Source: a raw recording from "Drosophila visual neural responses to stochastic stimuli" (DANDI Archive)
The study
The authors manipulate ion channel expression or synaptic output in single cell types of the Drosophila motion-detection circuit and image the direction-selective T4 (light-edge) and T5 (dark-edge) neurons, to ask how input timing relates to speed tuning.

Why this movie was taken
It is one of many recordings collected to compare manipulated flies with controls. By its label (T4T5_GC6f_Mi4) this female is a genetic control: Mi4 driver, no manipulation. Mi4 gives inhibitory input to T4. Two-photon imaging (930 nm) of the optic lobe in a living fly; T4 and T5 express GCaMP6f, brighter as calcium rises. Left: fluorescence, fixed contrast. Right: dF/F against each pixel's 25th percentile in the clip, -100% (black) to +696.7% (white), so no change is dark grey. Clip 0-59.69 s, 195 frames, 4 raw frames averaged each (about 0.31 s), assuming 13 Hz (a header says 3 Hz). Visual stimuli were used, but their timing and type here are not stored. Scale and orientation unknown. Stored frames appear motion-corrected; 554 of 780 raw frames were shifted back, leaving black margins and possible jumps and edge artefacts. Horizontal stripes or uniform flicker are probably stray stimulus light. The clip was not chosen for its content.

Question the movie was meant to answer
Does T4/T5 calcium fluorescence change during the session in this control fly, and if so where and when?

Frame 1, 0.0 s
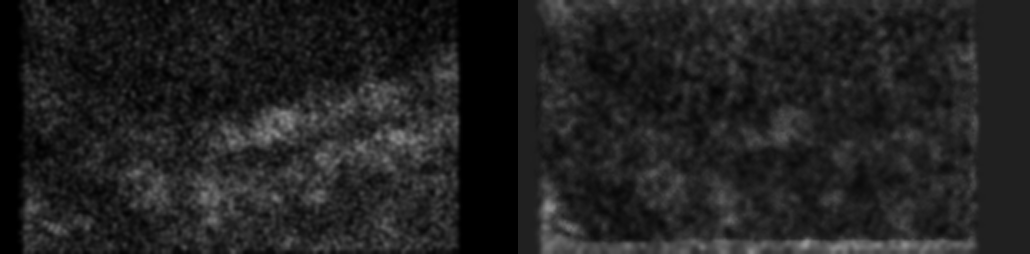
T4 and T5 neurons are the first strongly direction-selective cells in the fly's motion pathway. From other work, T4 dendrites in the medulla compare inputs from neighbouring points in space and respond to moving light edges, while T5 dendrites in the lobula do the same for dark edges. Each has four subtypes, one per cardinal direction, whose axons end in separate layers of the lobula plate. Mi4 supplies delayed GABAergic inhibition to one side of the T4 dendrite, helping to suppress motion in the non-preferred direction, so altering its timing could shift speed tuning. This female carries the Mi4 driver without a manipulation, so her T4/T5 calcium signals should reflect the normal circuit.

At the start, the labelled neurites rest at low calcium: GCaMP6f is dim, concentrated in two roughly parallel oblique bands with patchy signal along them. These are probably axon terminals in adjacent lobula plate layers, though the frame alone cannot identify them. Most of the tissue lies near its own baseline. A patch in the upper band is slightly raised, which could be weak local activity or noise. The stronger values at the field's edges are more likely motion-correction artefacts than neuronal responses.

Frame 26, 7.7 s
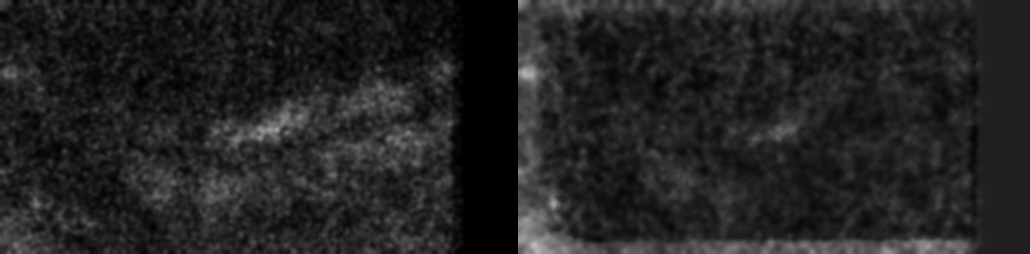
T4 and T5 neurons stay near resting calcium over most of these eight seconds, with no coordinated rise along either band as might be expected if a strong preferred-direction stimulus crossed their receptive fields. Two local changes stand out. A patch of the lower band brightens by about 1.2 s, then fades unevenly until it is barely above baseline at 7.7 s. The far end of the upper band, at the field edge, is three to four times brighter in raw GCaMP6f signal at 0.9-1.5 s than from about 3.7 s on, although a similar strip of tissue is still in view at 2.8 s, when it has already dimmed. Both could be a few terminals briefly active, or tissue moving through the focal plane.

The raised patch in the upper band recurs in every sampled frame, but its raw fluorescence hardly changes. Brighter neurites lying over pixels with a low baseline explain this better than noise or sustained input, since a real calcium response would make the raw signal rise and fall. Most other bright spots at the field edges come and go as the tissue shifts, so they do not establish calcium responses. Without stimulus timing, this quiet could mean no stimulus or an ineffective one.

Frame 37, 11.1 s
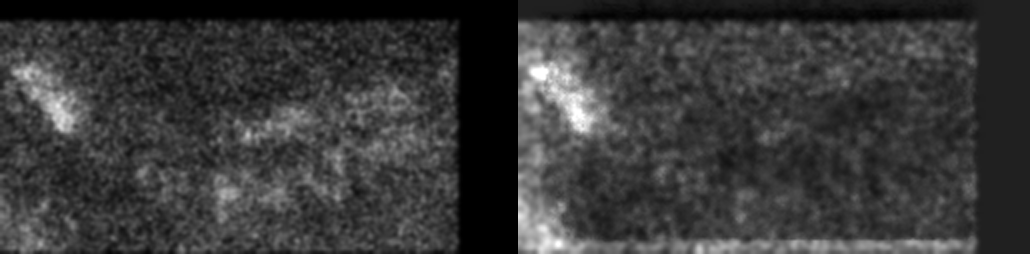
T4/T5 neurites now show the first strong, coherent calcium rise of the clip. A band close to the field edge, running obliquely to the two resting bands, is near baseline at 10.5 s, already bright at 10.8 s and the brightest structure at 11.1 s. It is bright in raw fluorescence too, so its dF/F signal is not just a low edge baseline. A faint streak there at 9.2 s shows that the neurites were already in view at low calcium, so this is activation of tissue that was present, although a change in depth could add to it.

The two original bands stay in place without a matching rise, apart from a small patch in the lower band that is raised from 10.2 to 10.8 s and weakens by 11.1 s. Such selectivity would fit a stimulus driving one directional subtype or one region of visual space.

Diffuse light begins to rise in unlabelled tissue from about 9 s and has doubled by 11.1 s. It also rises at about the same clip time in two other control flies, so it is probably light from a shared stimulus. The T4/T5 response therefore comes while the scene seems to be brightening.

The recurrent edge spot, which I treated as probable artefact, may partly be the tip of this band.

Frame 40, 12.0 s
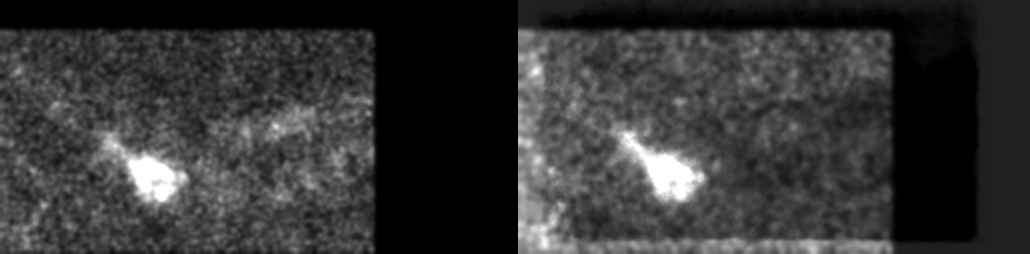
A calcium response is now travelling through the active T4/T5 neurites, recruiting them one after another. At 11.1 s GCaMP6f is bright in the segment nearest the field edge. By 11.4 s two foci are lit, the newer one farther along the band toward the resting bands. That focus is still there at 11.7 s as another lights up ahead of it, while the first segment fades. At 12.0 s the strongest signal is a broad cluster at the leading end, with a thin tail behind.

T4/T5 neurites are laid out retinotopically, so an edge crossing neighbouring receptive fields would probably produce this sequence. The fading behind it suits GCaMP6f decay. Tissue movement is large here, but the upper resting band keeps its place while the active site advances, so a simple shift is a poor explanation; focal drift may still contribute.

The resting bands show no comparable rise. With this progression, the selective activation I noted earlier looks more like local visual-space recruitment, though subtype selectivity remains possible.

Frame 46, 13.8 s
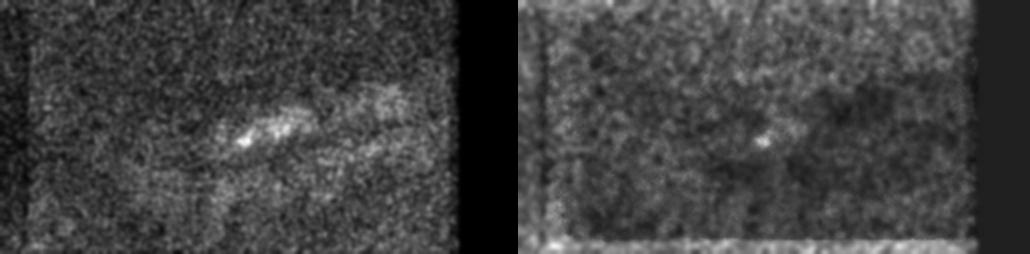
The calcium wave reaches its last neurites and dies out, returning most of the active T4/T5 path to near baseline by 13.2 s. At 12.3 s a new GCaMP6f focus lights up ahead of the still-bright cluster. By 12.6 s that cluster has dimmed, and the newer focus dominates, with small puncta at its leading end, perhaps individual terminals. One spot lingers at 12.9 s. From the outer end of the path to this last focus, the peak takes about 1.5 s to travel. The fast decay fits brief input followed by GCaMP6f clearance, with no sustained drive.

The last foci lie in line with the near end of the lower band, so the "separate group" I described is probably a continuation of that layer. The rest of the band shows no comparable rise, so the stimulus probably ended or left the effective receptive fields.

From 13.5 s the upper-band patch brightens modestly, by about a quarter over the surrounding tissue at 13.8 s. Its raw signal held steady while the wave passed, so it had not faded earlier; rising diffuse light had only reduced its contrast. Weak calcium activity in a few terminals is possible, as is a change in focus.

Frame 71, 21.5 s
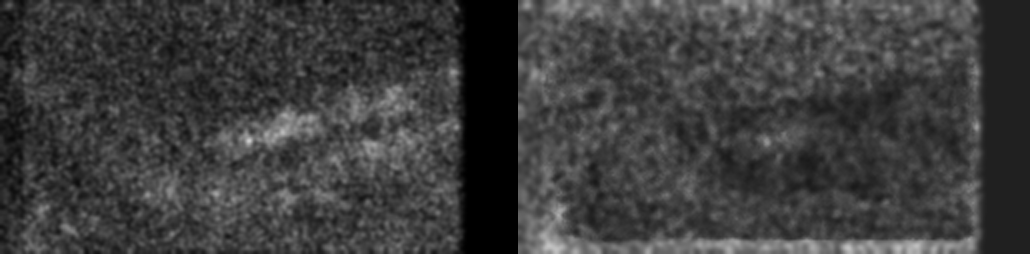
T4/T5 neurons settle back toward resting calcium, and no second travelling response appears. The remaining signal is confined to the upper band, where two compact GCaMP6f puncta stand out from 14.1 to 15.1 s. They weaken by 15.4 s and have largely faded by 17.8 s, but one brightens again at about 18.5 s before only a weak trace is left at 21.5 s. These could be a few terminals or varicosities receiving brief, repeated input, since one calcium transient would probably decay faster.

My uncertainty about focus remains. The puncta keep the same place along the band each time, so lateral movement is a poor explanation, but small drifts in depth could still make them come and go.

The lower band's spots at 19.1 s lack a clear dF/F rise, so they do not establish activation. The bands look darker than their surroundings in dF/F because diffuse light adds a similar amount everywhere, which is a smaller fraction of the brighter resting neurites. This is not evidence of inhibition. That light stays high until about 20 s and starts to fall by 21.5 s.

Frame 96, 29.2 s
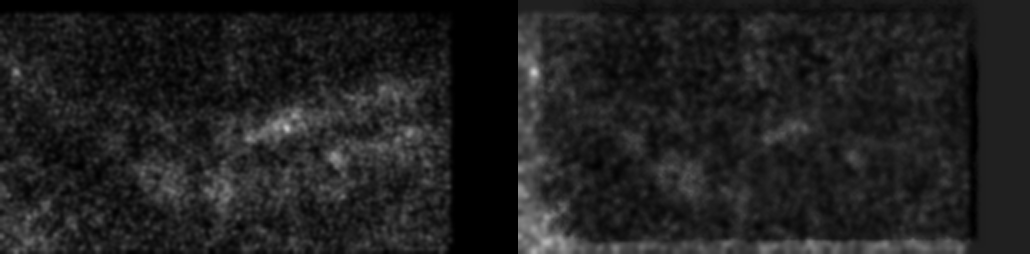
T4/T5 neurons produce a second travelling calcium response, weaker than the first. It is preceded by a brief flash in the upper-band puncta at 22.2 s and by a short streak at the near end of the lower band from 22.8 to 23.7 s. GCaMP6f then brightens at the outer end of the oblique path at 23.4-23.7 s, farther in at 24.0 s, at the junction with the lower band at 24.6 s, and at the band's near end at 24.9 s, with a weaker rise farther along by 25.5 s. This order repeats the first wave along the same neurites in about the same time, so a second edge crossing the same region of visual space is probable.

The continuous sequence shows that the oblique path joins the lower band. The upper band also brightens modestly at about 25 s, but the image is strongly shifted then, so calcium and focal changes cannot be separated. A faint elevation near the junction lingers to about 28 s and has almost gone by 29.2 s.

Diffuse light falls to about half its former level during this response. If it comes from the stimulus, this wave came as the scene darkened and the first as it brightened. In other work, T4 and T5 cells of one directional subtype end in the same layer, so T4 could have dominated the first wave and T5 this one, but both carry GCaMP6f and cannot be told apart here.

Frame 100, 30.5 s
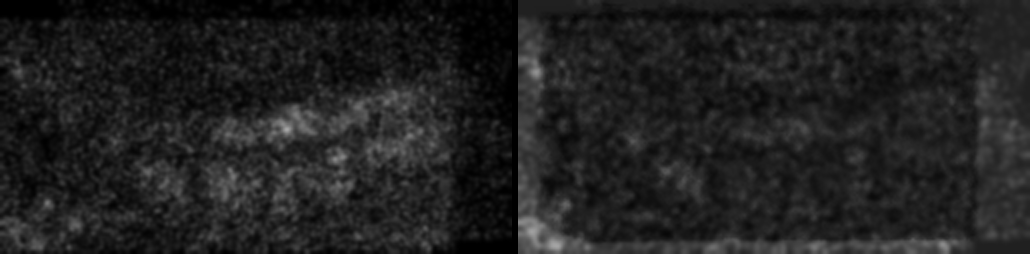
T4/T5 neurons stay close to resting calcium over this 1.3 s, with no new travelling response. The upper band carries a weak, slightly elongated GCaMP6f elevation from 29.2 to 29.8 s, which flattens by 30.5 s. This could be a small calcium change in a few terminals, but it is too near the frame-to-frame variation to count as a clear response. Its final softening is also ambiguous, because the 30.5 s frame seems to average raw frames with different motion shifts, which blurs fine neurites.

The patch near the lower-band junction, left from the second response, remains only faintly above baseline. Several seconds is long for a single GCaMP6f transient, so weak continuing input or a changed focal depth is more likely than slow decay alone. Neither band is recruited along its length, suggesting no strong effective stimulus is reaching these neurons now.

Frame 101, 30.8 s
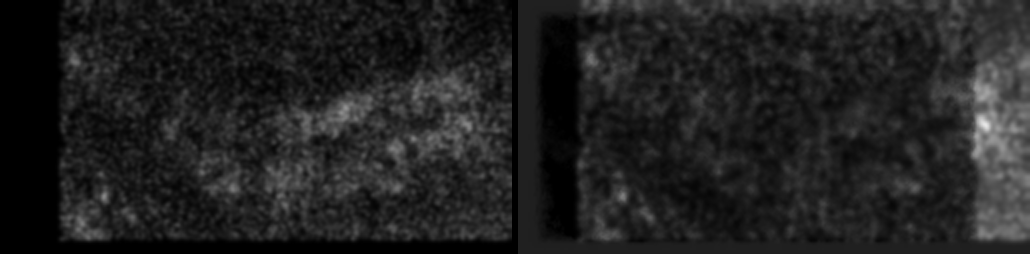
T4/T5 neurons show no new calcium response in this step. Both bands and the small bright spots flanking them shift sideways together and keep their spacing and relative GCaMP6f brightness, as expected if the whole image was displaced in the motion-corrected frame. A travelling response would instead light successive neurites while the resting bands held still, as at 11-12 s.

The strong dF/F strip at the far end of the bands is therefore probably not activation: labelled neurites now lie over pixels that are often blank margin, so their baseline is very low, and the rise stops at a straight border with no matching flare in raw fluorescence.

The patch near the lower-band junction is still faintly visible in raw signal but has lost most of its dF/F excess at its new position. Part of the lingering elevation I linked to continuing input or focal depth may therefore reflect position against the local pixel baseline.

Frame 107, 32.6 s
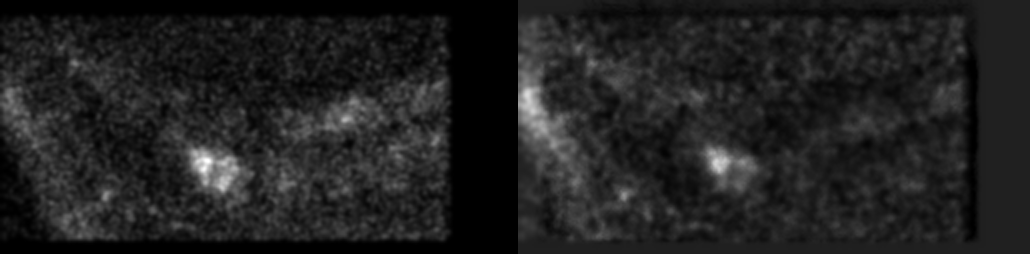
T4/T5 neurons at the near end of the lower band begin a third strong calcium response. After quiet through 31.7 s, GCaMP6f brightens there at 32.0 s along a short oblique streak. By 32.3 s the signal is concentrated in a compact focus, and by 32.6 s in a two-lobed cluster, the newer lobe nearer the lower band. Onset precedes the large image displacement, and the upper band stays in place, so lateral movement is a poor explanation. The lower band looks dimmer at 32.6 s, so a depth change may add to the later increase.

This site was also active in both earlier responses, so a recurring stimulus in that part of visual space probably drives these neurites.

A curved band also appears at the outer edge at 32.6 s. It lies well beyond the oblique path of the first two waves, so it is a different structure, perhaps labelled neurites in a neighbouring neuropil. Its dF/F is unreliable over often blank pixels, but its raw signal is more than half that of the cluster, so it may be active too. It enters view with the displacement, so its onset cannot be dated. The far-end dF/F strip holds steady until the field moves, supporting my artefact reading.

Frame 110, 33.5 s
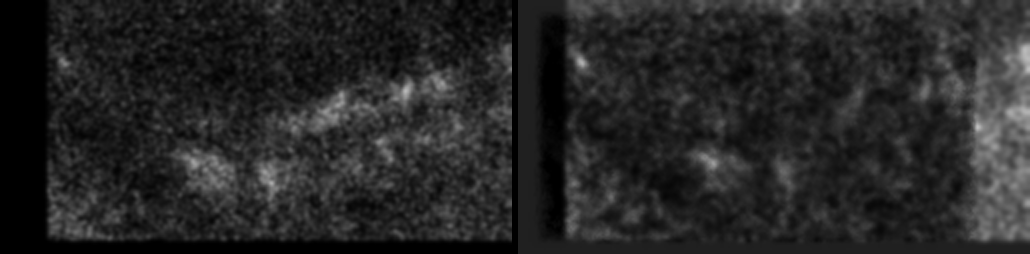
The third calcium response of the T4/T5 neurons peaks and begins to fall. The two-lobed cluster stays bright through 32.9 s, weakens by 33.2 s, and at 33.5 s is only moderately above baseline. This drop within about 0.6 s fits a brief input ending, with calcium leaving the neurites and GCaMP6f releasing it.

A smaller patch farther along the lower band becomes visible at 33.2 s and is clearer at 33.5 s, as the cluster fades. This could be the next retinotopic neighbours being recruited, in the same direction as the first wave. The rise is modest, however, and it comes as the tissue swings back and puncta in the upper band sharpen too, so a return of focus could cause some or all of it, and could also speed the cluster's apparent decline.

The outer oblique band leaves the field, so its loss says nothing about calcium, and the far-end dF/F elevation returns with the displacement, as expected for a low-baseline artefact.

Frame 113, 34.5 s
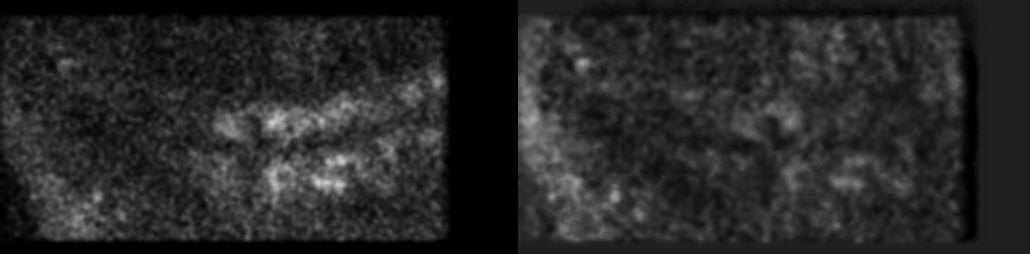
The third calcium response of the T4/T5 neurons fades where it began, and activity appears in both bands farther in. The first cluster is near baseline by 33.8 s, while the neighbouring patch stays only faintly raised. At 34.2 s two compact GCaMP6f puncta, perhaps terminals, light up still farther along the lower band, and at 34.5 s they remain bright. This could be retinotopic neighbours driven in the same direction as the first wave, but the link between cluster and puncta is weak, so the puncta may begin a separate response.

The near end of the upper band lights up in the same frame as the puncta. By 34.5 s a further patch extends it outward, beyond the end of the resting band. This suggests that a second layer is responding, with its activity moving away from the band. The image shifts at 34.2 s and the gap between bands sharpens, so a new focal depth may add to the signal, but the outward step at 34.5 s is harder to explain that way.

Diffuse light is rising again, from about 33 s, as it did around the first wave. The far-end dF/F strip disappears with the field shift, again as expected for an artefact.

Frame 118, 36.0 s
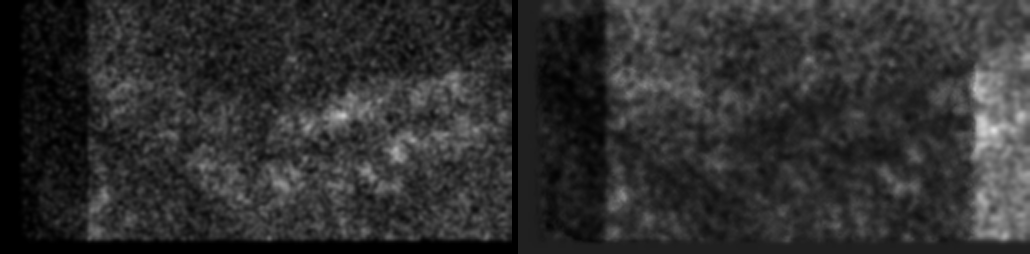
T4/T5 neurites in both bands now carry a strong, brief calcium response that moves outward. In the upper band, GCaMP6f surges in one compact focus at 34.8 s, just beyond the near end that lit up first. By 35.1 s a second focus lies beyond it, away from the rest of the band, and at 35.4 s that outer focus outlasts the fading first. By 35.7 s only a diffuse glow remains, farther out still. The upper band's resting patch holds its place without brightening, so I now favour real activation over the focal change I raised at 34.5 s.

The lower band follows a similar course. The puncta lit at 34.2-34.5 s fade, the junction cluster brightens a second time at 35.1-35.4 s, and weak signal is left on the oblique path at 35.7-36.0 s. The two layers are therefore recruited at nearly the same stretch of the map at about the same time, as expected if one edge crosses both. This outward order is the reverse of the first two waves. In other work, adjacent lobula plate layers often prefer opposite directions, but activity in both layers means that this response does not separate them.

The curved band at the outer edge is also brighter in raw signal at 35.1-35.4 s than at 34.5 s. Both near ends are quiet by 36.0 s, consistent with brief input. The returning far-end dF/F strip is again artefact.

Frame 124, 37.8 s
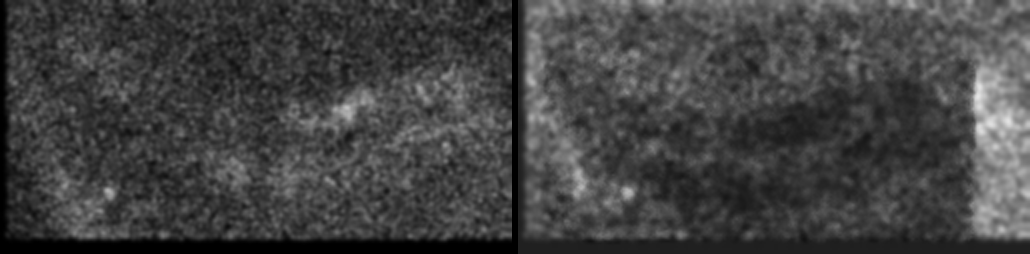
T4/T5 neurons in both bands remain near resting calcium after the outward response, and no new wave travels along either band. The upper band keeps its resting GCaMP6f pattern, and its compact patch at 37.8 s has no matching dF/F rise. The outer part of the oblique path keeps a faint glow until about 37 s, perhaps the tail of the outward sweep. The lower band stays distinct until 37.2 s, then loses definition by 37.5-37.8 s. Diffuse light climbs by about a third over the same time and veils dim neurites, so falling calcium or Mi4 inhibition is not needed to explain this, although movement within the averaged frame may also blur it.

The curved outer band returns to view from 36.9 s as the blank margin retreats. Its raw signal is now only about a third of its level at 35.1-35.4 s, so its broad dF/F elevation is not evidence of activity. A compact punctum near its inner end is different: at 37.8 s it is bright in raw fluorescence as well as dF/F, but was not distinct at 37.5 s. It lies well away from the neurites recruited in the first wave. It could be a terminal starting to respond, but a single frame during tissue movement cannot establish that.

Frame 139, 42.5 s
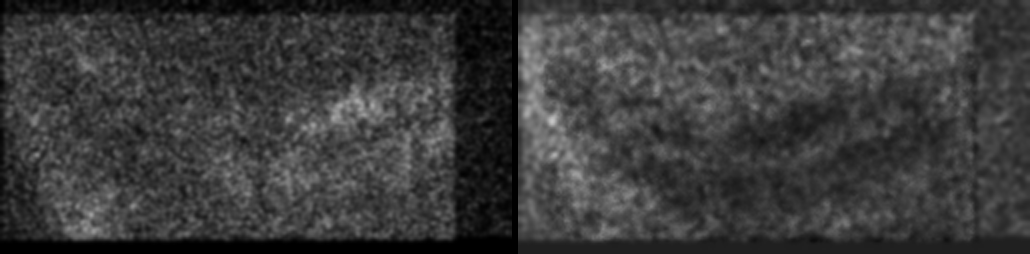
T4/T5 neurons stay near resting calcium through these 4.7 s, and neither band starts another travelling response. The upper band keeps its familiar GCaMP6f patch in raw signal at every sampled moment, without a dF/F rise to match. Its contrast therefore reflects resting indicator level, labelling density or focus, not new activity.

The punctum that stood out at 37.8 s is no longer distinct at 38.2 s, although its site is still in view, and no neighbours light up after it. It returns clearly at 41.5 s, is weaker at 41.8 s and is not distinct at 42.5 s. One terminal may be receiving brief, isolated input, but a small neurite passing through focus would look similar, so this was not the start of a wave.

The curved outer band stays at a low raw level whenever it is in view, so its dF/F elevation follows the margin and is not a response. Diffuse light holds steady at a high level almost throughout. If it reflects the stimulus, the scene is not changing overall brightness, and probably no strong effective edge is reaching these neurites.

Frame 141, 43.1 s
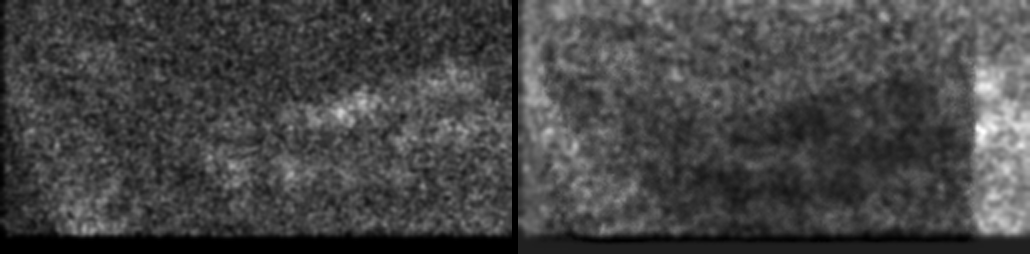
T4/T5 neurons remain near resting calcium over these 0.6 s, with no travelling response in either band. Two small patches at the near end of the lower band, where the third response began, look more distinct in raw GCaMP6f signal at 42.8 s and are still visible at 43.1 s. Their brightness above the surrounding tissue stays within its usual scatter, and neither grows nor spreads. Diffuse light does not fall as they sharpen, so less stray light is not the reason; better focus or steadier alignment is more likely than new calcium entry, though weak input to a few terminals remains possible.

The far ends of both bands come back into view as the blank margin fills. Their strong dF/F at 43.1 s stops at the same straight border as before, while raw fluorescence there is only resting-level, so this is again the low-baseline artefact. The neurites were re-exposed, with no sign that they were activated.

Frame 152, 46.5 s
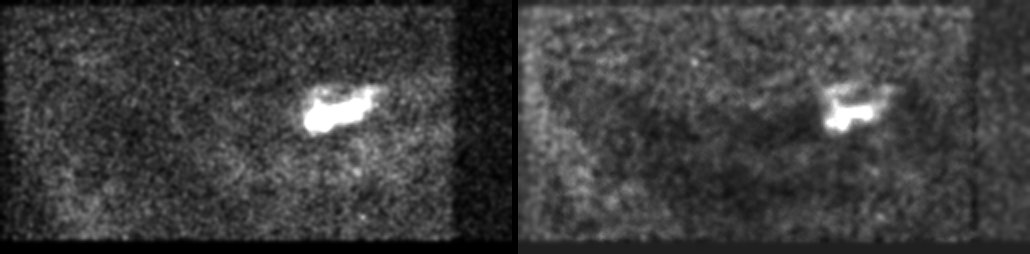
T4/T5 neurites in the upper band suddenly produce a very strong local calcium response after nearly three quiet seconds. Through 45.8 s, the band keeps its familiar resting GCaMP6f patch, with no matching dF/F rise. The patch's raw signal is already about half as bright again at 46.2 s and roughly three times its resting level at 46.5 s, when a compact oblique cluster at the patch saturates the raw display and the dF/F scale, with a thinner arm alongside, perhaps a group of terminals and a neighbouring neurite. A rise within about 0.6 s fits a strong effective input, probably preferred motion crossing a small part of visual space.

The neighbouring upper band does not rise with it, and the lower band shows only weak puncta, so recruitment is spatially restricted. The field shifts in both frames, but the first increase is seen in the patch at its usual place, so lateral displacement is a poor explanation; a depth change could contribute. Direction of spread cannot be judged yet. The far-end dF/F strip disappears as that edge goes blank, again as expected for an artefact.

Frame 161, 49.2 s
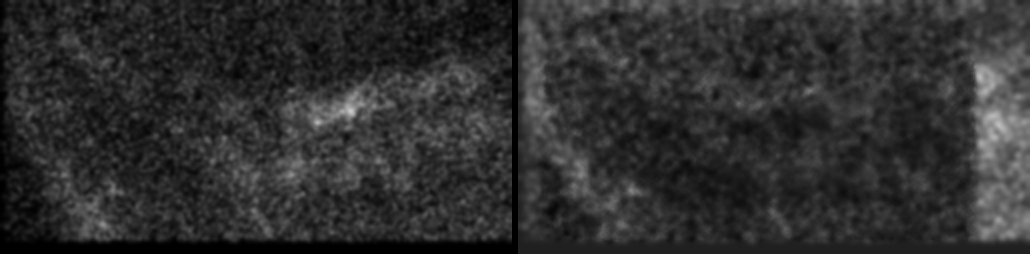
A calcium response now travels out of the upper band through successive T4/T5 neurites, then dies away. The saturated cluster stays very bright at 46.8 s and has lost about three quarters of its excess by 47.4 s, when a new two-lobed GCaMP6f focus lights up beyond the band's near end. At 47.7 s the signal extends farther out, and by 48.0 s the focus has gone, leaving weaker, diffuse signal and a punctum. At 48.3 s only one compact spot remains at the field border, and it has nearly vanished by 48.6 s.

The resting patch holds its place throughout, so the advance is not tissue displacement, and a depth change, which I raised at 46.5 s, is now a weaker explanation. The patch itself remains slightly above its earlier level at 49.2 s, perhaps through weak continuing input or a small change in focus. The direction matches the outward spread at 34.8-35.4 s, but this time the lower band takes almost no part. A moving edge exciting retinotopic neighbours in turn would probably produce this, with the later dimming reflecting weaker drive or neurites leaving the imaging plane.

Diffuse light falls by nearly half over this interval, so the response probably accompanies a darkening scene. No wave continues at 49.2 s; the returning far-end dF/F strip is again artefact.

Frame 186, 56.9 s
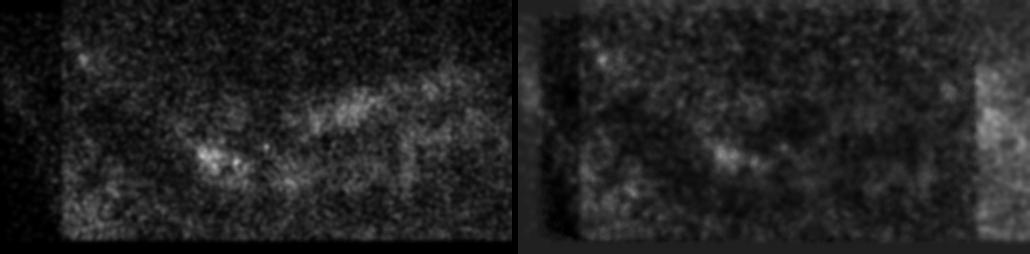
T4/T5 neurites at the near end of the lower band start responding again after about seven seconds near resting calcium. Through 55.7 s, the upper band keeps its resting GCaMP6f patch, and the faint lower-band patches at 51.7-52.9 s neither grow nor spread. The first rise is seen at 56.6 s, and by 56.9 s a compact cluster with a few flanking puncta, perhaps terminals, is bright in both raw fluorescence and dF/F. The upper band holds its position from 55.7 s without brightening, so lateral movement is a poor explanation, though a depth change could contribute.

This is the site where the third response began, so the same part of visual space is probably being driven again. The clear responses, starting near 11, 23, 32, 34, 46 and 57 s, fall around the times when diffuse light rises or falls, and the long quiet stretches fall where it is steady. Here it has stayed low since about 50 s and has not yet begun to rise. If it reflects the stimulus, a new edge may just be entering these receptive fields. One site active in successive frames cannot show the direction of spread. The elevations at the field's edges still follow the margins and are not evidence of activity.

